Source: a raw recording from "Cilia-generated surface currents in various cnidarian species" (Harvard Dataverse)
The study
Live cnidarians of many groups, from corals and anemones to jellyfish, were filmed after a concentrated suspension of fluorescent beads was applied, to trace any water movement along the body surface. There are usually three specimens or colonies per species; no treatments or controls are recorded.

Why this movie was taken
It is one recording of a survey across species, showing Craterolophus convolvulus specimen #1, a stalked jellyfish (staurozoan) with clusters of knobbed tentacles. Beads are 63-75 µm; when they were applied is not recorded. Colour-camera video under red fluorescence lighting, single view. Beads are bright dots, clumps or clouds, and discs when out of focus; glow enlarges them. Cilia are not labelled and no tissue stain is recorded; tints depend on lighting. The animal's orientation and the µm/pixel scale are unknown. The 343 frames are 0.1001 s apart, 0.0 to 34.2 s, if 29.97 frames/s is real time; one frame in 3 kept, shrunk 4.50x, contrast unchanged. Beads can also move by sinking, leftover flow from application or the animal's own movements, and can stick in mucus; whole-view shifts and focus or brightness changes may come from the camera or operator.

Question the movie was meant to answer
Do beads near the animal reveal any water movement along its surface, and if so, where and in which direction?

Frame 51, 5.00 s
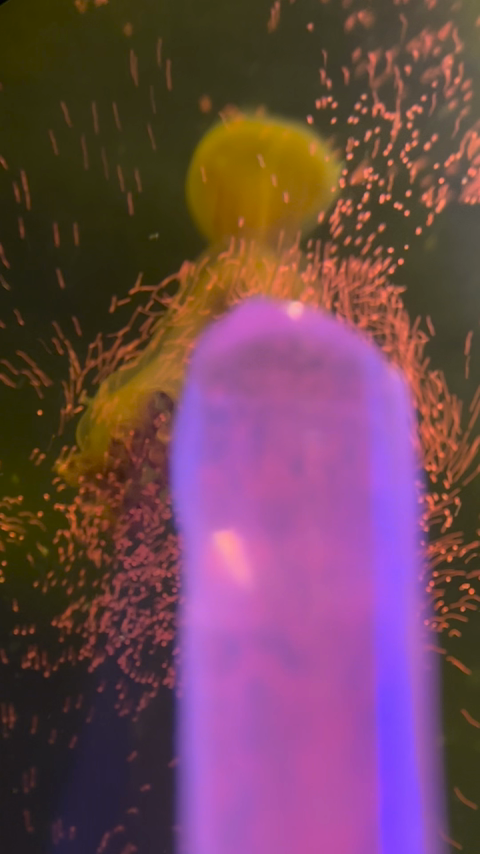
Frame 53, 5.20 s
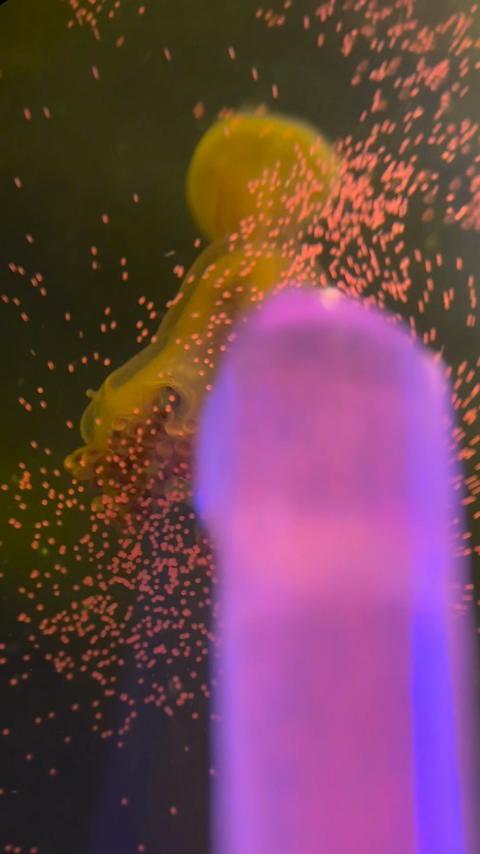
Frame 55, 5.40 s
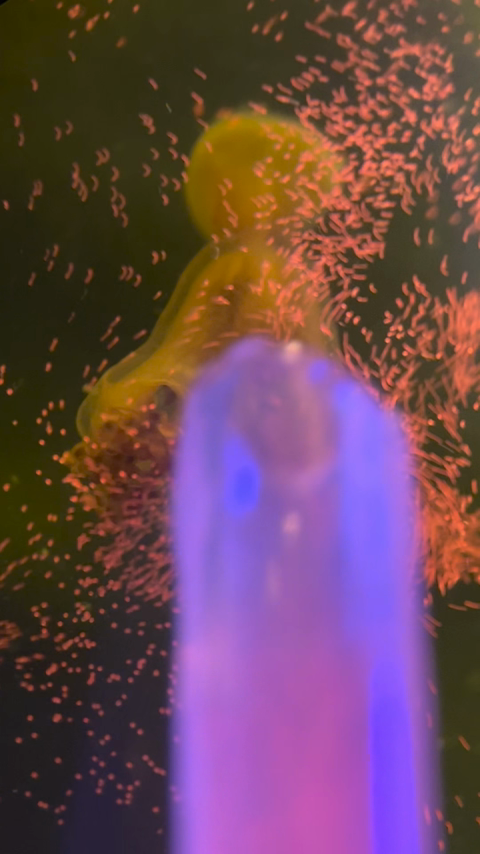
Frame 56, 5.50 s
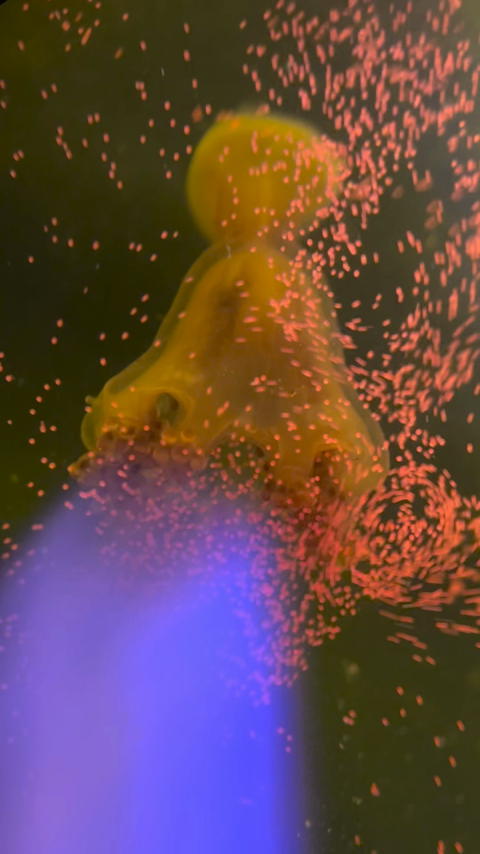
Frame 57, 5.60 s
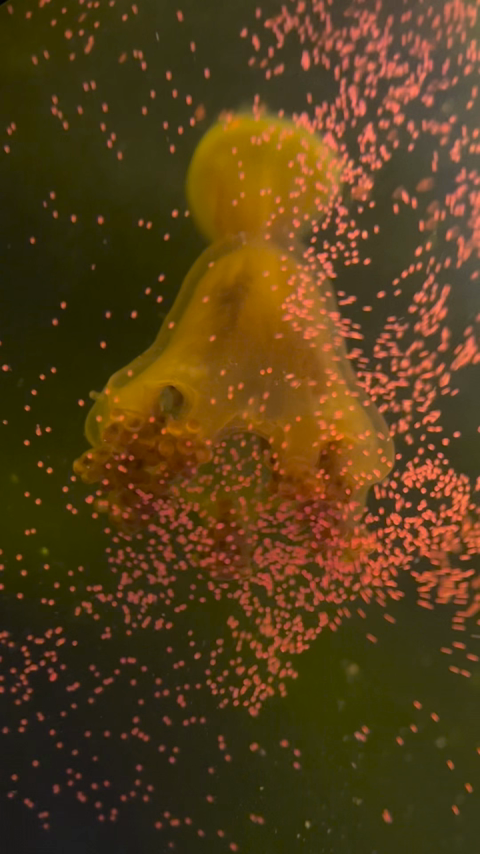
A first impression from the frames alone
The half-reopened animal contracts again, arm by arm, after the water pushes have ended. The notes record low arms still hanging at 6.7 s, then snapping in one after another between 6.9 and 7.3 s, each within about 0.2 s. The sheets bracket this: the arms hang at 6.8 s and the bay is filled with dark tissue by 7.8 s. No pipette or bead streaking accompanies it, and it comes about 1.5 s after the last push. Stalked jellyfish have a separate longitudinal muscle for each arm (established). The serial recruitment suggests a signal travelling around the rim or separate triggers on each arm. Beads settling on the knobs, afterdischarge of the nerve net and spontaneous activity are all possible (inference). The arms that stayed out in the first contraction are the ones that fold now, which hints at thresholds that differ between arms.

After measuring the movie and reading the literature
Stalked jellyfish arms fold again, two-step
In one event in one of three stalked jellyfish, about 1.4 seconds after the pipette left view and while the water was still moving, three arms that had been hanging out folded in quickly, two neighbours first and the third about 0.2 seconds later; what triggered it cannot be told.

What could not be settled comes first. The water was unsteady before the event: bead shifts below right of the animal reached the search limit 0.2-0.3 s before onset, with poor match scores, so a flow trigger is not excluded. The undisturbed baseline is only 2.3 s. The serial order did not repeat: in specimen 2's one fast movement, all four arm patches started in the same 0.1 s interval.

What is seen is one event in one of three animals. A stalked jellyfish, recently squirted with beads, had most arms drawn in while three lower arms still hung. The left and centre-back tips jump up by about 40 and 70 px between frames 70 and 71; the right arm stays put until frame 71 and folds over frames 72-73. So there are two steps, roughly 0.2 s apart, not a one-by-one series. Reopening took seconds.

Active flexion is by far the likeliest cause: arms sweep upward while beads below drift down, the stalk is still, and beads streak with the moving arm. Muscle is inferred, not seen. A water impulse at frames 91-93 drew no refolding, but most arms were folded then, so that counts little.

Several parts of the first reading fail or weaken. Beads do streak. The water was not quiet. The idea that arms which stayed out first fold now is mostly unseen: two were behind the pipette, and the third was already partly drawn in. Half-reopening is slight in two arms and reversed in the third.

The trigger is open: after-effect of the jets or continuing flow, beads on the arms, or spontaneous activity. Specimen 2's fast movement in still water, about 13 s after its pipette left, shows that abrupt movement needs no current push, but it is a crown-wide movement of different form. Specimen 3 only reopened slowly. The two-step folding itself repeats in 0 of 2 excerpts.

Nothing in the recording's processing could create the fold, although one frame in three limits the delay to about 0.1-0.3 s, and a single view hides some arms.

The source paper already states that staurozoans show sporadic contractions. The nearest behaviour I opened is in Haliclystus sanjuanensis: spontaneous bending of single and multiple arms, and of adjacent arms on prey capture. What is left is one rough inter-arm delay in another genus, of low interest without full-rate video and undisturbed animals.

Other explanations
Triggers, none tested. (1) Delayed reaction to the jets, afterdischarge, or continuing unsteady flow: about 40%. For: 1.4 s after the last pipette frame, water still moving, unsteady bead shifts 0.2-0.3 s earlier. Against: no step at onset. (2) Beads on the arms, a prey-like response: about 30%. For: dense beads over d and e, carried into the bay; prey makes adjacent arms bend to the mouth in Haliclystus. Against: beads present for over 1 s first, no delivery to the mouth seen. (3) Spontaneous: about 23%. For: specimen 2 moved in still water. Against: different, crown-wide and simultaneous form; animal also disturbed earlier; no fold in the 2.3 s before disturbance. (4) Passive displacement or bump: about 7%. Against: arms move up while open-water beads drift down; stalk still. Order: a signal round the rim fits c+d then e, but equally does independent triggering; n = 1 delay, c and d not resolved, and specimen 2 shows simultaneous onset. Arm-specific thresholds: not testable, because two of three arms were hidden in the first contraction.

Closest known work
Nearest: PMC10512941 (opened, passages), Haliclystus sanjuanensis. Same: spontaneous bending of single and multiple arms; one or more adjacent arms bend to the manubrium on prey capture; muscle bands reach the eight arms. Differs: another genus, no timing, no beads. PMC13111671 (opened, passages), source paper: sporadic contractions in staurozoans stated; no kinematics. PMC5088631 (opened, passages): staurozoan muscle anatomy; no timed arm behaviour. Westlake and Page 2017: seen only as a citation, not opened. Left as new: one rough timing (two arms, then a third about 0.2 s later) in one Craterolophus.

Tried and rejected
Whole-frame differencing: dominated by beads. Bead displacement histograms, patch matching and bulk shift: all unreliable before about frame 68, so they cannot rule out an earlier pulse. d's tip track is noisy after frame 71 because beads sit in the bay. Detector hits at main frames 277-279 and 286-287 show no arm folding. Earlier draft called specimen 2's movement a right-arm sector event; a check showed all four arm patches starting together, so that was dropped. Searches for timed arm-by-arm contraction, feeding behaviour and Craterolophus by name found nothing closer. Projection, averaging and excerpting: the movie is a single-view, complete recording, one frame in three, shrunk 4.5x. Subsampling cannot create a fold that spans frames 70-73, but it does limit the delay to about 0.1-0.3 s and could hide a c-d difference. Single view could hide movement in the front or overlapped arms, so 'three arms' means three seen. The other two movies are excerpts, so their absence counts are weak.

